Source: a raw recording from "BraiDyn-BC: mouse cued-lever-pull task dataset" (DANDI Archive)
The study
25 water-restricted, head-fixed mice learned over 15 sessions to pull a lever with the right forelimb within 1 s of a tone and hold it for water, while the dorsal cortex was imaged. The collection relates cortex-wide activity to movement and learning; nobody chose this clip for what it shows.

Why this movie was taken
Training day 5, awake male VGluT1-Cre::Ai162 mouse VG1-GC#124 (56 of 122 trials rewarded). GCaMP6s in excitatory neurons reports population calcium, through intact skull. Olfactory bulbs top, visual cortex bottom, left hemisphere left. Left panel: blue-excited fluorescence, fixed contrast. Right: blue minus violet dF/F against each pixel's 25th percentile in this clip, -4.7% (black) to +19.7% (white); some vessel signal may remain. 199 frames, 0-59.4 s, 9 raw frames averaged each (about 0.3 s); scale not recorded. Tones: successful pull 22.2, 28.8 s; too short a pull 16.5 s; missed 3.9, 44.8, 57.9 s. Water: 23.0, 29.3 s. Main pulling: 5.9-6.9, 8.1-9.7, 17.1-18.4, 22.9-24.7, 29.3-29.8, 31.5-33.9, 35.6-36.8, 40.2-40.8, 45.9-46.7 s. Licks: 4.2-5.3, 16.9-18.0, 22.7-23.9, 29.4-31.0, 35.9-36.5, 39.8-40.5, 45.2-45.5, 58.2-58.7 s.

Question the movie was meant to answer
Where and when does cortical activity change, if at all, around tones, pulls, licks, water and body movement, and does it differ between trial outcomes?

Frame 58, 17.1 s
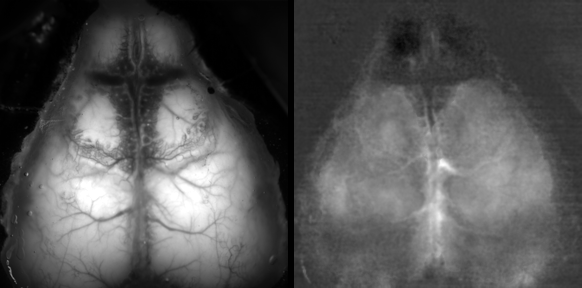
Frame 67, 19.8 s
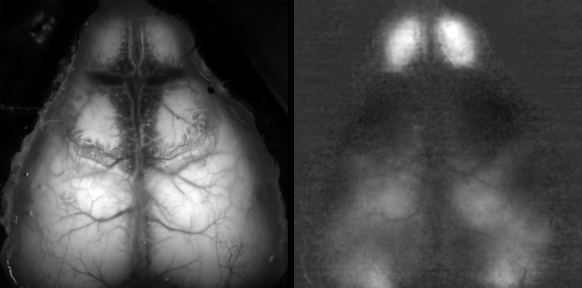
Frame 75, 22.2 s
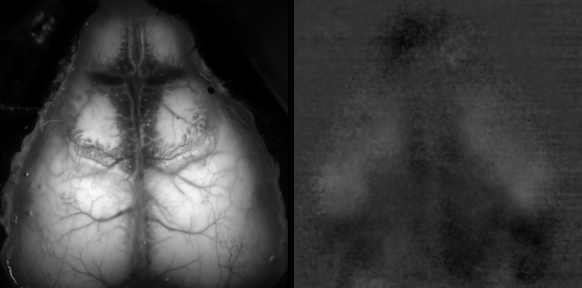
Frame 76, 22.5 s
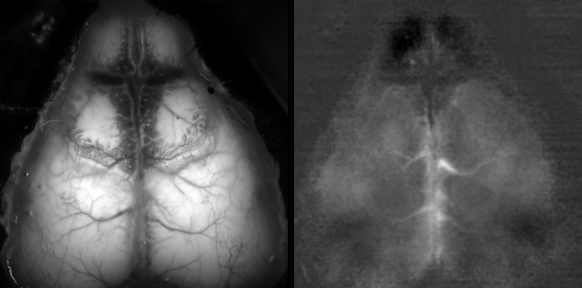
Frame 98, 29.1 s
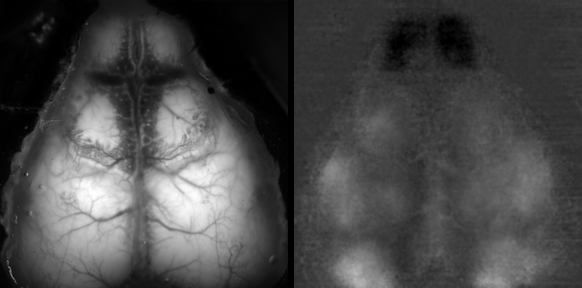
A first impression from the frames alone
Bulbs and lateral frontal cortex often work as a seesaw. The notes treat the bulbs as partly independent of cortex, but the frames suggest a sign rule with lateral frontal cortex. When the bulbs sit at or near their floor, paired frontal patches are up (15.0, 28.8, 35.4, 49.2, 57.6 s; weakly 22.2 s). When the bulbs are bright, lateral frontal cortex is often low (1.5, 11.7, 19.8, 33.3, 47.7 s). Exceptions are clear: both are up at 6.0 and 23.7 s, and moderate bulbs coexist with a left frontal patch at 52.5 s. Mitral and tufted activity is known to follow sniffing. It is inference that calm breathing and active sniffing mark two opposed cortical modes, or that a common arousal signal drives both with opposite sign. Blood signal shared by both regions would not easily give opposite signs, although different local blood timing could.

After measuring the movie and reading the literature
Bulb and frontal-cortex seesaw, in one clip
In one of six one-minute clips the olfactory bulbs tended to be bright when the side of the frontal cortex was dim; the other five did not show this, and what did recur, in 41 of 48 licking bouts, was frontal cortex up and bulbs low at the lick, with the bulbs usually rising over the next few seconds.

The decisive tests named by the first reader (full session, airflow, blocked nostrils, GFP mice) could not be run, and the one replication test available went against the claim: the same-time seesaw appears in 1 of 6 movies. The other five give -0.14 to 0.16, including two more sessions of the same mouse.

In this clip the opposition is in the pixels. Bulb and lateral frontal traces correlate at -0.38, similarly in each third, p = 0.014; the patch is bilateral, and blue light alone shows it, so blood subtraction did not make it. It is not a rule even here: frontal cortex was above its median at 4 of 13 bulb troughs and below it at 8 of 12 peaks, and across the other movies at chance, 28 of 56 and 25 of 54. Averaging could hardly produce it, but picking a one-minute excerpt could.

What recurs is the pattern around licking. In 41 of 48 bouts, in four mice, lateral frontal cortex was above and the bulbs below their means at the lick, and in 43 of 48 the bulbs were higher 0.9-3 s later. With bouts every few seconds a late follower looks like an opponent. This is my preferred account, at about 50%.

Several measurements count against it. Lick-predicted traces do not give a more negative same-time correlation than shifted lick times in any movie (p = 0.19 here), and at 0.9 s they do so in 3 of 6. In the other two sessions of this mouse licks explain only 7-8% of bulb variance. After lick regression a lagged negative relation persists here and in one other mouse (-0.40 and -0.36), while the other four movies show none; the lick-free stretch at 47-57.9 s still gives -0.48. Unregistered mouth movement, arousal, breathing or chance could each supply this.

Seen: correlation, its place, and the lick-bout pattern. Untested: every cause. No pupil, jaw or airflow trace was available.

Nearest known work is the source paper: bulb activity follows pupil dilation, and secondary motor cortex recovers quickly. Voltage imaging finds zero to slightly negative pupil coupling in lateral motor cortex; another study warns that zero-lag correlations mislead when bout length varies; awake bulb output tracks sniffing. I found no printed bulb-frontal comparison, but its ingredients are known.

Verdict: a modest correlation in one clip, no general sign rule, and two opposed modes not supported.

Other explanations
1. Arousal with regional sign (pupil-linked bulbs, lateral motor cortex neutral or slightly opposed): about 20%. For: OB correlates with posterior cortex in 6 of 6 movies (0.23-0.68); paper text on pupil; PMC11209646. Against: LF sign not repeated in 5 of 5; OB-movement correlation in the same 2 s is only 0.09-0.33 in two of six movies. Not testable without pupil.
2. Chance alignment of about 12 slow bulb cycles in an excerpt chosen before this pair of regions was picked by eye: about 15%. For: p only 0.014, and 0 of 5 repeats.
3. Breathing-linked opposition of two cortical modes: about 8%. For: residual lagged relation in 2 of 6 movies. Against: 0 of 5 repeats at zero lag, residual p 0.28-0.75 in the other four movies. No airflow record.
4. Residual blood signal: about 4%. For: midline vessels brighten with licks; the clip subtracts violet at unit gain where the authors regress it. Against: blue alone shows the opposition, and violet is small and same-signed in both regions around licks.
5. Global signal: partialling out the cortical mean makes OB-LF negative in 6 of 6 (-0.19 to -0.65), but S1-LF also turns negative in 5 of 6, so this is not specific evidence.

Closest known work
Nearest: PMC12307678 (opened, passages), same dataset; OB follows pupil and MOs recovers quickly. Left as new: only the direct OB-LF comparison and the count at lick bouts (41 of 48).
PMC11209646 (opened, passages): voltage-pupil coupling strong in medial somatomotor cortex, on average zero to slightly negative in lateral motor cortex. Same regional logic; no bulb in the passages read.
PMC5883328 (opened, passages): arousal effects differ in sign and time course by area; zero-lag correlations mislead when bout length varies. No bulb in the passages read.
PMC8285666 (opened, passages): orofacial sensorimotor cortex transiently suppressed while other areas activate. No bulb in the passages read.
PMC3610170 (opened, passages): awake bulb output predicted by sniffing. PMC7378796 (opened, passages): bulb neurons lock to sniffs. No neocortex in either.

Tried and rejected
Clipping: at most 6.7% of OB values at black, none in LF; not the cause. Averaging: 0.3 s frames and discs hide single sniffs but cannot create a multi-second opposition present in the blue channel; the per-pixel 25th-percentile baseline only offsets and scales. Excerpting: the clip is about 4% of the session (1,791 of 45,413 raw frames), so the clip-specific correlation could be an excerpt effect. Blood signal alone rejected. Misplaced discs: the lowest cortical pixel elsewhere is -0.08 to -0.31; rec_16130662 and rec_16130776 do show small frontal patches. Global-signal partialling not informative. Positive control: left and right bulbs correlate at 0.86-0.97. The lick-predicted correlations, first taken as strong evidence, were reduced after the shifted-lick null. Not runnable: full session, airflow, nostril block, GFP mice. Searches for a widefield bulb-neocortex opposition found none; the lick-breathing search gave nothing usable.

